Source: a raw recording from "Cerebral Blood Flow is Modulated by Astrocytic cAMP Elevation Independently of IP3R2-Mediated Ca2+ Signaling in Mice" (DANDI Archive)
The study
The authors ask whether a rise in cAMP in astrocytes, the cells that wrap the brain's blood vessels, changes vessel diameter, and whether that needs calcium release through IP3 receptor type 2. bPAC, a bacterial enzyme that makes cAMP under blue light, was expressed in mouse cortical astrocytes by AAV.

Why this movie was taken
It is one of many recordings with different pulse lengths, in bPAC and control mice; nobody chose it for what it shows. This is a bPAC mouse (C57BL/6j female, 11 weeks, ketamine-xylazine anaesthesia), given one 200 ms blue pulse at 18.9 to 19.1 s; an even flash then is light leaking into the camera. Somatosensory cortex is seen from above with a one-photon macroscope. Left: fluorescence of the astrocytic cAMP indicator Pink Flamindo (brighter when cAMP rises); vessels are dark. Right: smoothed change from the first 18 s (mid-grey none, white brighter, black dimmer; limits ±22.8%). The clip is an excerpt, 0 to 119.2 s, 150 frames 0.8 s apart, each averaging four raw frames. Single cells are not resolved. Blood volume, movement and bleaching also change brightness; neither motion nor bleaching was corrected. Scale not recorded; the view may be rotated or mirrored.

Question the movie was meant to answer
Does the indicator signal over the cortex change after a brief blue pulse, and if so when, where and in which direction?

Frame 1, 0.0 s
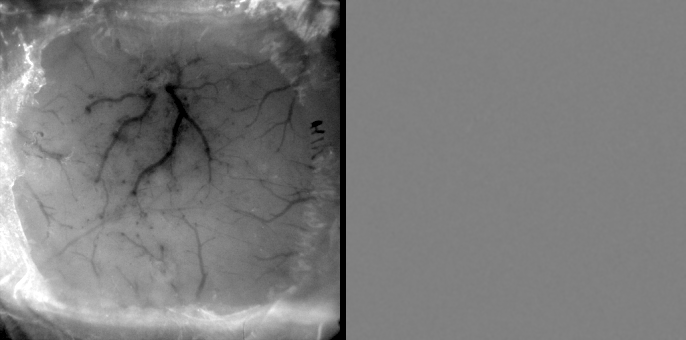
Astrocytes tile the cortex beneath this window and press their endfeet against its vessels, so a chemical signal inside them could reach the vessel wall. Their cAMP is normally set by adenylyl cyclases, driven for instance by noradrenaline, and by phosphodiesterases that break it down. Here the astrocytes also carry bPAC, so a blue pulse should make cAMP directly, without a receptor. Pink Flamindo would report the rise by brightening. The wider study asks whether that rise alters vessel diameter and whether this needs IP3R2-dependent calcium release; this recording can address only the indicator signal.

At present, before the pulse, the system is at rest. The cortex glows diffusely with pooled astrocyte fluorescence, and branching surface vessels stand out dark because blood carries no indicator and haemoglobin absorbs light. The thickest, darkest branches converge on a trunk and may be veins, but the frame cannot tell veins from arteries. The change map is almost uniformly neutral across cortex and vessels, so no region is far from its own 18 s average. That shows a level close to baseline, not that cAMP is low, although xylazine, which reduces noradrenaline release, probably keeps natural cAMP drive modest.

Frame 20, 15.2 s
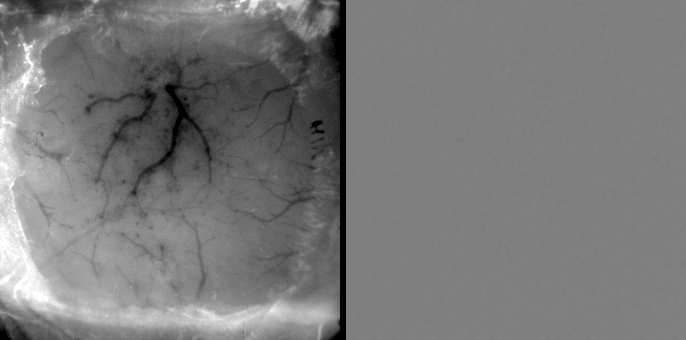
The astrocytes hold a steady state through the last seconds before the pulse: Pink Flamindo stays near its baseline across the whole cortex, and no patch or vessel border brightens or dims beyond the frame-to-frame grain. The simplest reading is that cAMP synthesis and phosphodiesterase breakdown remain balanced. A spontaneous surge of noradrenaline could in principle raise astrocytic cAMP, but nothing widespread of that kind appears. The light used to image the red indicator probably activates bPAC little, and the flat signal gives no sign of cAMP building up during imaging, although a constant dark activity of the enzyme would be hidden in the baseline.

The surface vessels keep their course and apparent width, so no large change in blood volume is evident either. Shifts of a percent or so, including slow bleaching, would barely register at this contrast. A clear departure after the pulse would therefore stand out against a quiet background.

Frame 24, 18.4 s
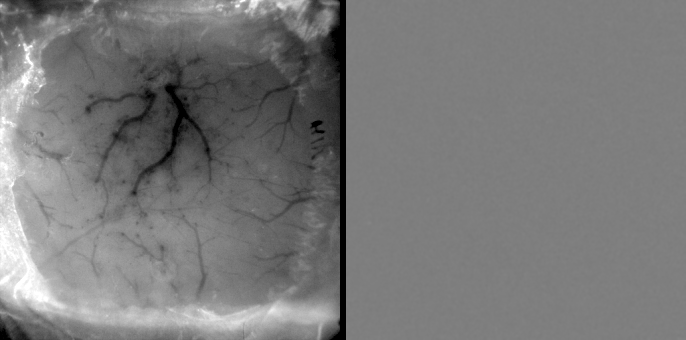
The astrocytes remain at their resting cAMP level up to the last moment before stimulation. Pink Flamindo stays within its frame-to-frame grain over the whole cortex, and neither the tissue along the large dark vessels nor the cortex between them drifts brighter or dimmer. No leaked-light flash is evident yet, so bPAC has probably not been driven, and nothing here can be counted as a response to blue light.

The vessels also keep their course and apparent width, so no large change in blood volume is under way as the pulse arrives. This matters for reading what follows: a rise in the indicator would not be the continuation of a visible spontaneous surge. Because the indicator reports the cAMP level rather than its turnover, astrocytes could still be making and degrading cAMP briskly at this steady level.

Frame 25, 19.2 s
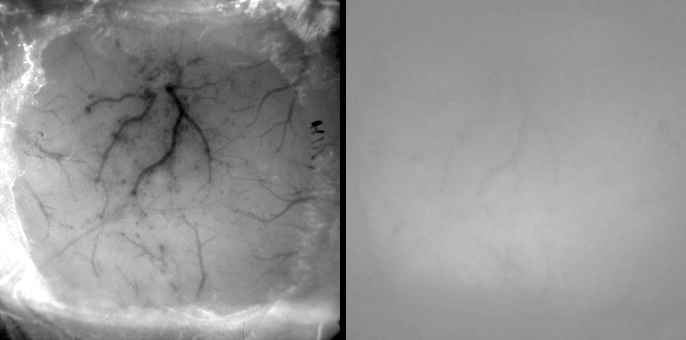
The astrocytes have just received the blue pulse, and bPAC is probably already making cAMP: its flavin-binding domain absorbs the light and its cyclase domain converts ATP to cAMP. In Xenopus oocytes its activity decays in the dark with a time constant near 10 s (PMC8522238), so synthesis should outlast this 200 ms pulse.

This frame mixes two signals. Leaked blue light reaches the bone and window margins as well as cortex within one frame; in longer-pulse recordings from this mouse and from a control, an exposure this short leaks only about 2 to 4%. The margins brighten by about 3 to 5%, but the cortex away from the venous trunk gains 8 to 10%, so much of that stronger band is probably Pink Flamindo already responding. Uneven illumination may add to it.

The surface vessels brighten less than the tissue around them, as expected where blood covers the astrocytes and absorbs light. They keep their apparent width, so no dilation or constriction is evident. Brightening that outlasts the light would separate the indicator response from the leak.

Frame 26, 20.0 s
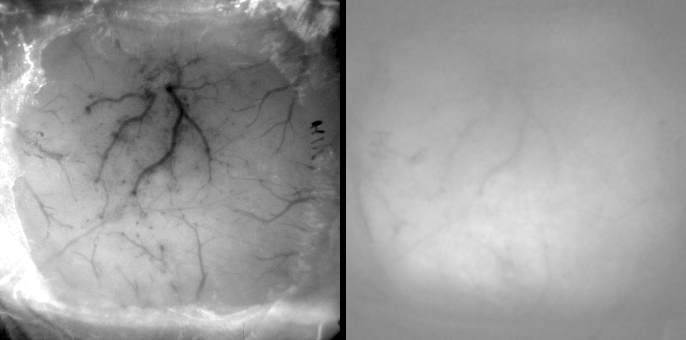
The astrocytes now appear to be accumulating cAMP: Pink Flamindo climbs from about 8 to 10% to 14 to 15% across the cortex away from the venous trunk after the blue light has ended, while the surrounding bone and window margins slip back slightly. Leaked light would fade everywhere together, so most of this signal comes from the indicator. A continuing rise fits bPAC staying active in the dark and making cAMP faster than phosphodiesterases remove it.

The rise is broad but uneven, strongest in the cortex farthest from the venous trunk, in the same pattern as at 19.2 s. More bPAC, more indicator or a larger light dose there could each explain it. The vessels change less, as expected where blood covers the astrocytes, and keep their apparent width. Blue light can also directly brighten some related red indicators (PMC3586699), but control mice in this dataset lose their brightening as soon as much longer pulses end, which favours cAMP made by bPAC.

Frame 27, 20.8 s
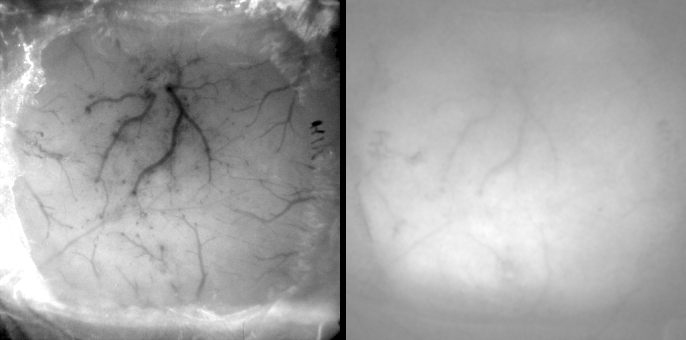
The astrocytes are still accumulating cAMP about 1.7 s after the light ended: Pink Flamindo brightens further over essentially the whole exposed cortex, to 17 to 19% above baseline away from the trunk. The bone and margins start to climb too, but only to about 2 to 6%, probably because cortical fluorescence scatters into them. bPAC is therefore probably still outpacing phosphodiesterases in the dark. A direct effect of blue light on the indicator should have appeared with the pulse and then faded; control mice given longer pulses show no brightening that outlasts the light, so the continuing climb points to cAMP.

The rise keeps its earlier pattern, strongest in cortex away from the venous trunk and weaker around it, with no front travelling between them. That fits astrocytes making cAMP locally wherever bPAC was lit, rather than passing it from cell to cell, although faster spread would be missed here. The large vessels brighten less than their surroundings and keep their apparent width, so a visible loss of absorbing blood does not explain the increase. Smaller changes in capillary blood volume could still contribute.

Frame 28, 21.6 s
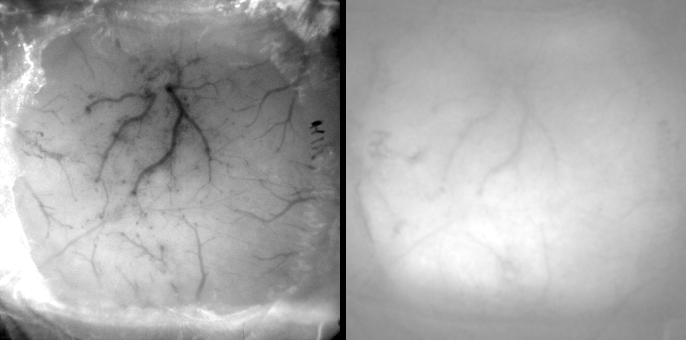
The astrocytes are still gaining cAMP about 2.5 s after the pulse: Pink Flamindo brightens a little more across the exposed cortex, while the margins stay much closer to baseline. bPAC's output therefore probably still exceeds breakdown by phosphodiesterases. The signal may lag the enzyme, since new cAMP must also bind the indicator and may be buffered by other targets such as protein kinase A.

The rise remains strongest in the cortex away from the venous trunk, where it nears the top of the map's range, so a plateau there could soon be a display limit rather than saturation of the astrocytes. I earlier offered more indicator as a reason for this pattern; because the map shows fractional change, that would matter mainly by outweighing non-responding background light.

The large vessels still brighten less than the tissue beside them and keep their apparent width, so no vascular response is resolved yet.

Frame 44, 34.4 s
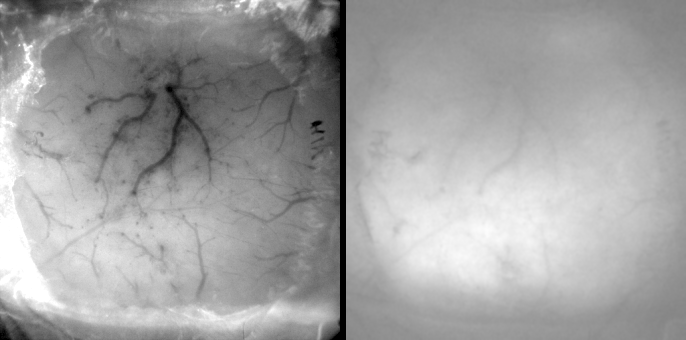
The astrocytes have passed their peak cAMP signal and are beginning to recover, at different rates across the cortex. Pink Flamindo peaks everywhere at about 24.8 s, nearly 6 s after the pulse, at about 21% in the far cortex and 9 to 14% around the venous trunk, and then declines slowly. The probable cause is bPAC relaxing in the dark, with a time constant near 10 s in other cells (PMC8522238), so that phosphodiesterases overtake synthesis.

The cortex around the trunk has lost about a third of its gain by 34.4 s, while the far cortex has lost only about an eighth. Weaker bPAC drive or faster breakdown near the trunk could explain the difference. The far astrocytes may also have brought the indicator near its ceiling: in another recording of this mouse, a pulse five times longer raises the far peak by only a tenth but the trunk peak by about 40%. A nearly saturated indicator would hide the first fall in cAMP.

Rising blood volume is another explanation: fuller small vessels would absorb more light and dim the tissue without any fall in cAMP. The large vessels keep their apparent width, but that does not exclude capillary or deeper arteriolar dilation.

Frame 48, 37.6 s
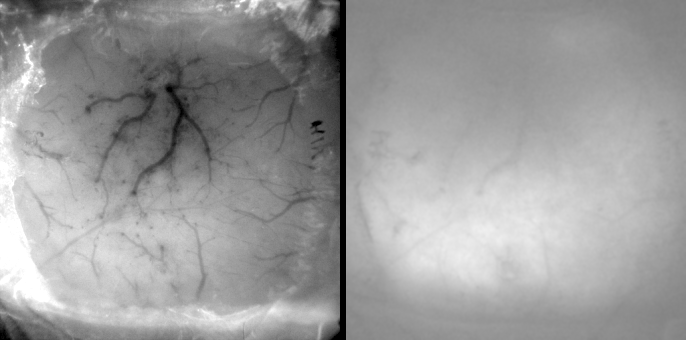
The astrocytes keep losing their cAMP signal, and the fall in the cortex far from the venous trunk is now gathering speed. Pink Flamindo there loses about 0.6% of baseline per second, roughly twice its earlier rate, and stands near 16%, while around the trunk it is down to about 5 to 8%. At about 18.5 s after the pulse, bPAC has probably relaxed enough in the dark for phosphodiesterases to dominate everywhere. The accelerating fall also fits far astrocytes whose indicator is coming off its ceiling.

The bright region seems to shrink away from the trunk, but no sharp front crosses the cortex. Astrocytes that gained less signal would return to baseline first, so this retreat needs no wave and no exchange of cAMP between cells.

The dimming is broad rather than confined to vessel borders, and the large vessels keep their apparent width. That fits falling cAMP, yet more blood in unresolved small vessels could dim the tissue just as smoothly. If the trunk region drops below baseline, cAMP clearance alone would become a less sufficient explanation.

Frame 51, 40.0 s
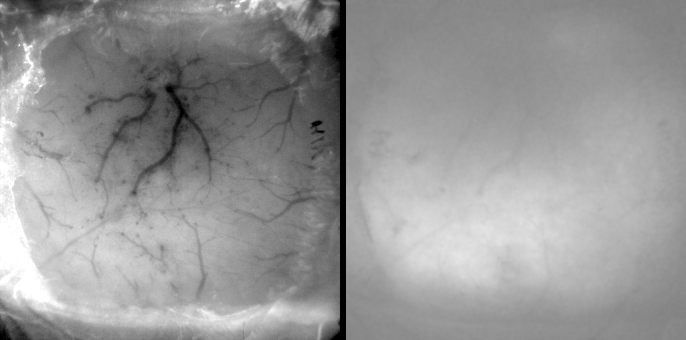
The astrocytes continue clearing their cAMP signal about 21 s after the pulse, without any new phase. Pink Flamindo dims in each frame: the cortex around the venous trunk keeps only about 4 to 6%, a little above the window margins, while the far cortex remains near 15%. Phosphodiesterases are probably outpacing whatever activity bPAC retains. The trunk region is still above its baseline, so cAMP clearance alone suffices there, although bleaching and blood volume could contribute.

The large vessels' faint imprints in the change map fade as the neighbouring tissue dims. Marked widening should instead have left darker borders, so this gives no sign of strong dilation in the surface vessels, whose width also looks unchanged.

In the far cortex, a small patch around a cluster of fine vessels remains dimmer than its surroundings. It has gained about a tenth less ever since the indicator first rose, and it now dims in step with its neighbours. Such a constant proportion fits a fixed local difference, such as weaker bPAC drive, less responsive indicator or more background light, better than a vessel that dilated late.

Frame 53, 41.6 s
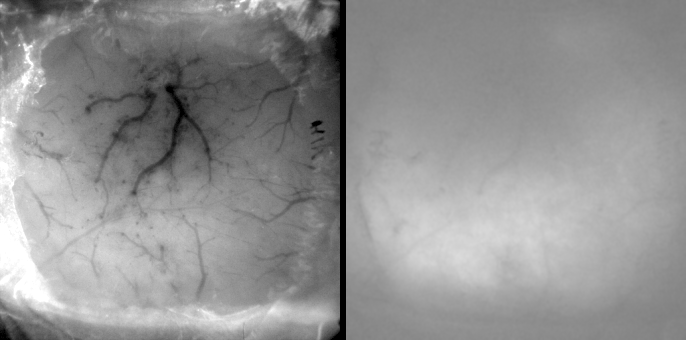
The astrocytes keep clearing their cAMP signal about 22.6 s after the pulse, and the far cortex now falls at its fastest so far. Pink Flamindo loses about 1% of baseline per second there and in the zone bordering the trunk region, compared with about 0.6% per second a few seconds earlier. Simple removal of cAMP in proportion to what is left would slow down as signal is lost, not speed up. The steeper fall fits an indicator leaving its ceiling, with phosphodiesterases working against little new synthesis from bPAC, although a spreading rise in unresolved blood volume could look similar.

The cortex around the venous trunk still stands about 3 to 5% above its baseline and has not dropped below the nearby margins. There is therefore no undershoot that would call for added absorbing blood.

The dim patch around the fine vessels in the far cortex persists without visibly spreading, so it probably marks a fixed local difference rather than a new event. The large vessels show no visible change in width.

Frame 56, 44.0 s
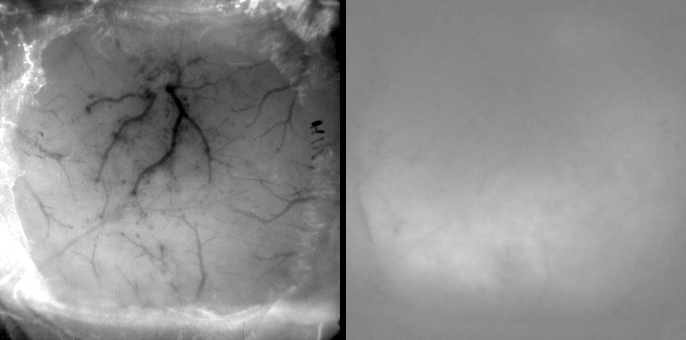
The astrocytes go on clearing their cAMP signal, now about 25 s after the pulse, with no second rise. Pink Flamindo in the far cortex drops from about 13% to 11% over the interval, and the trunk region, with less left, slips to about 2 to 4%. Phosphodiesterases are probably still ahead of any remaining bPAC activity. The far astrocytes nevertheless keep a clear gain, so a 200 ms pulse leaves an indicator signal that far outlasts the light.

The trunk region approaches baseline from above, so bleaching or extra absorbing blood gains no support there. The dim patch by the fine vessels stays in place and loses contrast as its surroundings fall, which fits a fixed local difference.

The faint vessel imprints in the change map fade steadily as the tissue beside them dims. They mark where blood covers responding astrocytes, so they need neither tissue movement nor a vascular response, and the large vessels show no visible change in width.

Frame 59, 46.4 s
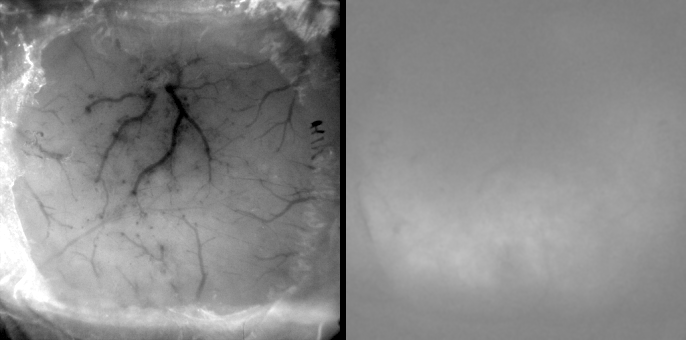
The astrocytes are still returning toward their resting cAMP level about 27 s after the pulse, and the far cortex is visibly lower than at 44.0 s. Pink Flamindo loses about 0.9% of baseline per second there, while the cortex around the trunk, with only 1 to 3% left, changes much less. Uniform bleaching is unlikely to be the main cause of this fall: it should lower both regions by a similar fraction, and the drift before the pulse was only about 0.02% per second. Clearance by phosphodiesterases with little new synthesis from bPAC fits better. The far astrocytes started higher, so they are simply later in the same recovery.

The remaining gain is faintly mottled, and the dim patch by the fine vessels keeps its place and outline. Local differences in bPAC drive, clearance or overlying blood could cause this texture. The large vessels keep their apparent width, so no surface response accompanies the recovery, although blood in unresolved vessels could still add to the dimming.

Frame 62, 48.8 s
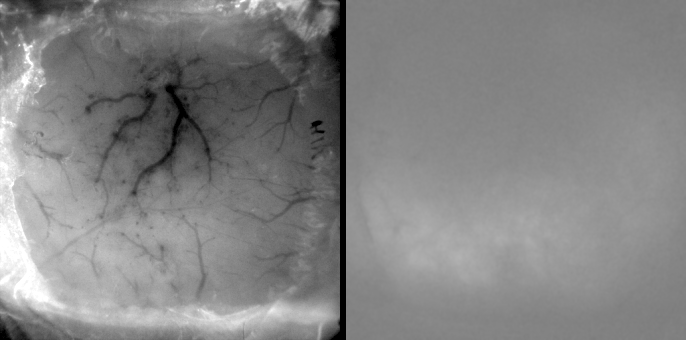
The astrocytes continue toward their resting cAMP level nearly 30 s after the pulse, with no second rise. Pink Flamindo falls at each step across the far cortex and the zone bordering the trunk region, which now blends more into the near-neutral tissue around the trunk. The far astrocytes still hold a modest gain of about 6%. Phosphodiesterases probably remain ahead of synthesis; in other cells protein kinase A can also speed up some of these enzymes, but this recording cannot test that.

The patches in the far cortex keep their places but do not fade alike. The dim patch by the fine vessels loses contrast, whereas two small bright foci stay about 1.2 to 1.3% above their surroundings while the tissue between them sinks, so their astrocytes keep a growing share of what remains. Gap junctions couple astrocytes and their main connexin can pass cAMP (PMC7866863), yet no visible spread evens out the foci, so local synthesis and breakdown probably dominate at this scale. Fixed differences in indicator could also preserve the pattern.

The trunk region shows no clear undershoot and the large vessels keep their apparent width, so no surface vascular response is resolved.

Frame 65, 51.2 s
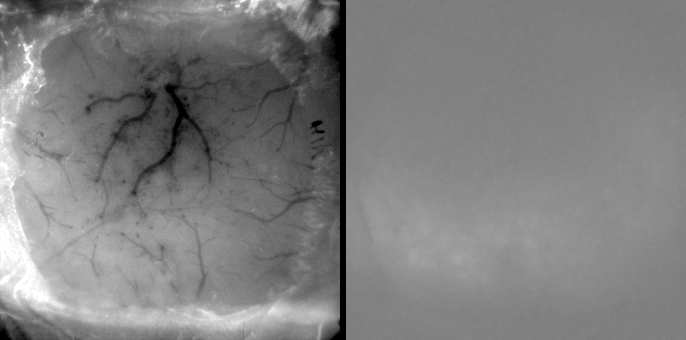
The astrocytes are near the end of their recovery, about 32 s after the pulse, with only a small cAMP signal left in the cortex far from the venous trunk, about 4% above baseline. Pink Flamindo dims at each step there, and the zone bordering the trunk region is now close to neutral. Phosphodiesterases probably still exceed whatever synthesis bPAC retains, and no second rise appears.

The remaining gain is clearest in a few small foci. The two brightest were already there within seconds of the pulse and have kept nearly the same height above their neighbours; they stand out now because the tissue around them has faded. They are probably sites of stronger bPAC drive or slower clearance, not new cAMP events. I earlier listed fixed overlying blood as a cause of such patches; in a fractional-change map its steady absorption largely cancels, though it could still shade bPAC from the pulse or raise the share of background light.

The trunk region shows no clear undershoot, and the large vessels keep their apparent width.

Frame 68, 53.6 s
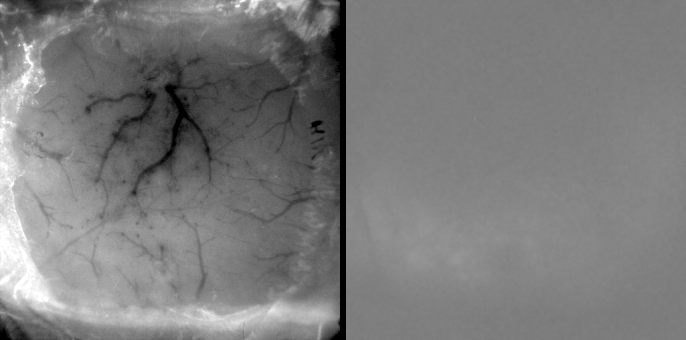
The astrocytes lose a little more of their remaining cAMP signal, about 34.5 s after the pulse, and no new phase begins. Pink Flamindo dims slightly across the cortex far from the venous trunk. The diffuse gain there is now barely above neutral, while the small foci stay in place as they fade. That fits phosphodiesterases finishing local clearance with little synthesis left from bPAC.

A neutral signal would not prove that the astrocytes are back at rest. In other work Pink Flamindo responds mainly to micromolar cAMP, whereas protein kinase A can respond to lower levels, so downstream signalling may outlast what the indicator shows. Uncorrected bleaching could also bring the trace to baseline early, and matters more now that the remaining gain is so small.

The trunk region shows no clear undershoot, and the large vessels keep their apparent width.

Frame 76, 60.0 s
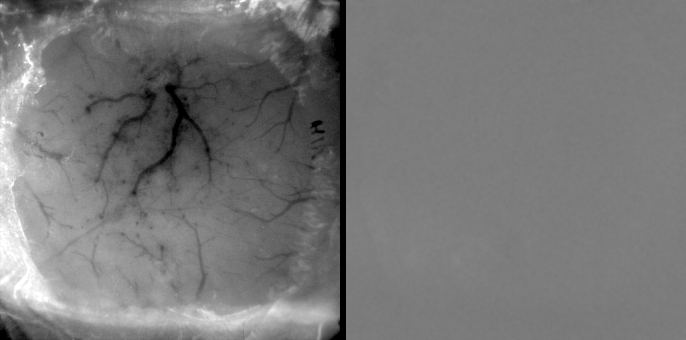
The astrocytes have lost almost all of their pulse-evoked cAMP signal by about 41 s after the light. Pink Flamindo fades gradually to near neutral across the cortex far from the venous trunk, which now lies less than 1% above the trunk region. Two small foci outlast most of the diffuse gain, in the same places as before; one is still just visible and the other is at the edge of detection. Those astrocytes may have started with more cAMP or cleared it more slowly.

The far cortex now nearly matches the trunk region. Uniform bleaching could lower both but would not erase the difference between them, so the convergence fits phosphodiesterases having removed the extra cAMP where bPAC drive was probably strongest. A local increase in unresolved blood volume could still contribute.

The indicator response thus rises over seconds and decays over tens of seconds, without a second rise so far. The trunk region shows no clear undershoot and the large vessels keep their apparent width, so no delayed surface vascular response is resolved.

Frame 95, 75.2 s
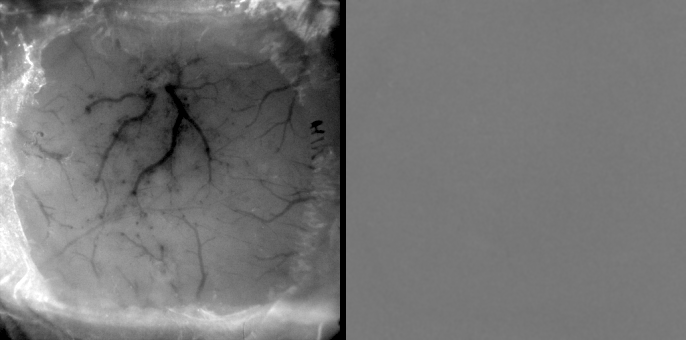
The astrocytes have now lost the last visible trace of their pulse-evoked cAMP signal. In the cortex far from the venous trunk, the faint Pink Flamindo gain fades between 60 and about 65 s, roughly 46 s after the pulse, and the brightest focus sinks into the grain over the next few seconds. No regional pattern then stands out through 75.2 s. The focus disappears in place, which supports slower local clearance or a larger starting rise rather than a new event. Phosphodiesterases have probably brought cAMP down to where any remaining synthesis no longer moves the indicator.

The whole field, window margins included, lies about 1.3% below baseline. That is where the slow drift already present before the pulse, about 0.02% per second, would have taken it. The drift therefore points to bleaching or a fall in illumination, rather than astrocytes dropping below resting cAMP, although a very small residual elevation could be masked. Neither the venous trunk nor the other large vessels visibly change width, and no second rise appears.

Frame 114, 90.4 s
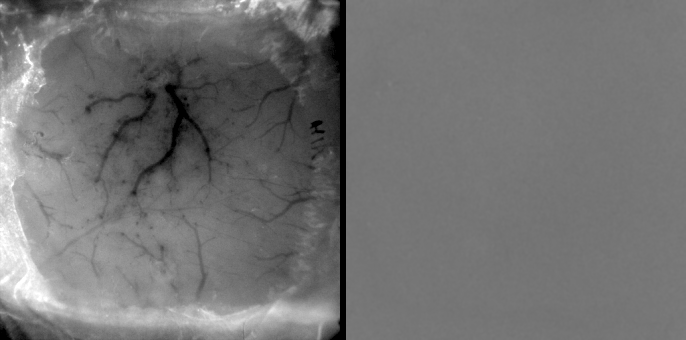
The astrocytes hold their recovered state from 75.2 to 90.4 s, about 71 s after the pulse. Pink Flamindo shows no second rise, and neither the far cortex nor the trunk region visibly separates from the window margins. The simplest reading is that bPAC has relaxed in the dark and phosphodiesterases again balance resting synthesis, with no sign that the pulse set off a self-sustaining cAMP response.

The far cortex, which gained most, lies about 0.3% below the trunk region, but so does the window margin beside it, so this small gradient is probably uneven drift rather than astrocytes dipping under their resting cAMP. Lasting phosphodiesterase activation by protein kinase A could in principle cause such a dip, but a low-affinity indicator would probably miss it, so the signal does not exclude one.

The whole field goes on darkening slowly, from about 1.3 to 1.7% below baseline, at close to its rate before the pulse, which fits bleaching or slowly dimming illumination. The large vessels keep their apparent width, so no late surface vascular response is resolved.

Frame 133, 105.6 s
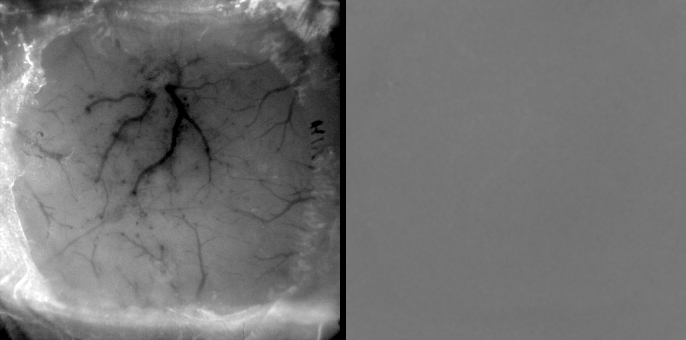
The astrocytes stay at their recovered cAMP level through 105.6 s, more than 86 s after the pulse, with no visible change. Apart from frame-to-frame grain, Pink Flamindo changes only by the slow darkening shared with the window margins, and the large vessels keep their apparent width.

This long quiet stretch strengthens the reading of the earlier decline. The shared drift continues at about 0.02% per second, as before the pulse, whereas the far cortex lost up to 1% per second during recovery. Bleaching therefore explains less than 1% of the roughly 20% fall between about 26 and 65 s. Extra blood masking a lasting cAMP rise would have had to cancel it in every region and hold that balance, which is less likely than phosphodiesterases clearing cAMP after bPAC relaxed. Smaller, slower changes in cAMP or capillary blood volume would still escape this map.

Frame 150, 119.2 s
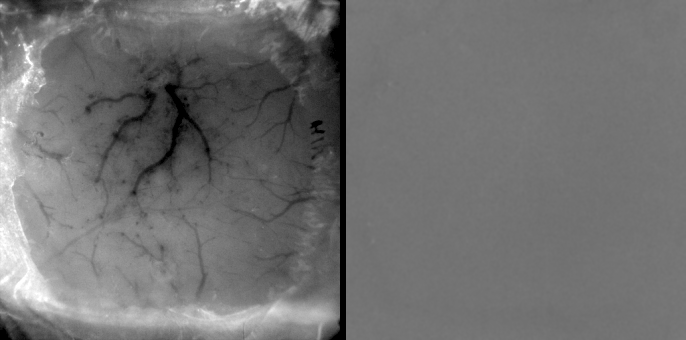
The astrocytes end the recording at their recovered cAMP level, 100 s after the pulse, with no visible response since 105.6 s. Pink Flamindo lies about 2% below baseline across far cortex, trunk region and window margins, where the drift seen before the pulse would have taken it. Synthesis and breakdown by phosphodiesterases are probably balanced again, and no delayed second rise appears.

Over the whole movie, the indicator brightened across the exposed cortex from the pulse, peaked nearly 6 s later, most strongly far from the venous trunk at about 21%, and faded by about 46 s. Its growth after the light ended and decay over tens of seconds fit bPAC making cAMP locally, relaxing in the dark and being overtaken by clearance. Control mice in this dataset given longer pulses show the light leak but no lasting rise, which supports that assignment, although few animals were compared and the controls had different pulse lengths.

The large vessels never visibly change width, but smaller vessels are unresolved, and calcium and IP3R2 were not measured, so the vascular question stays open here.

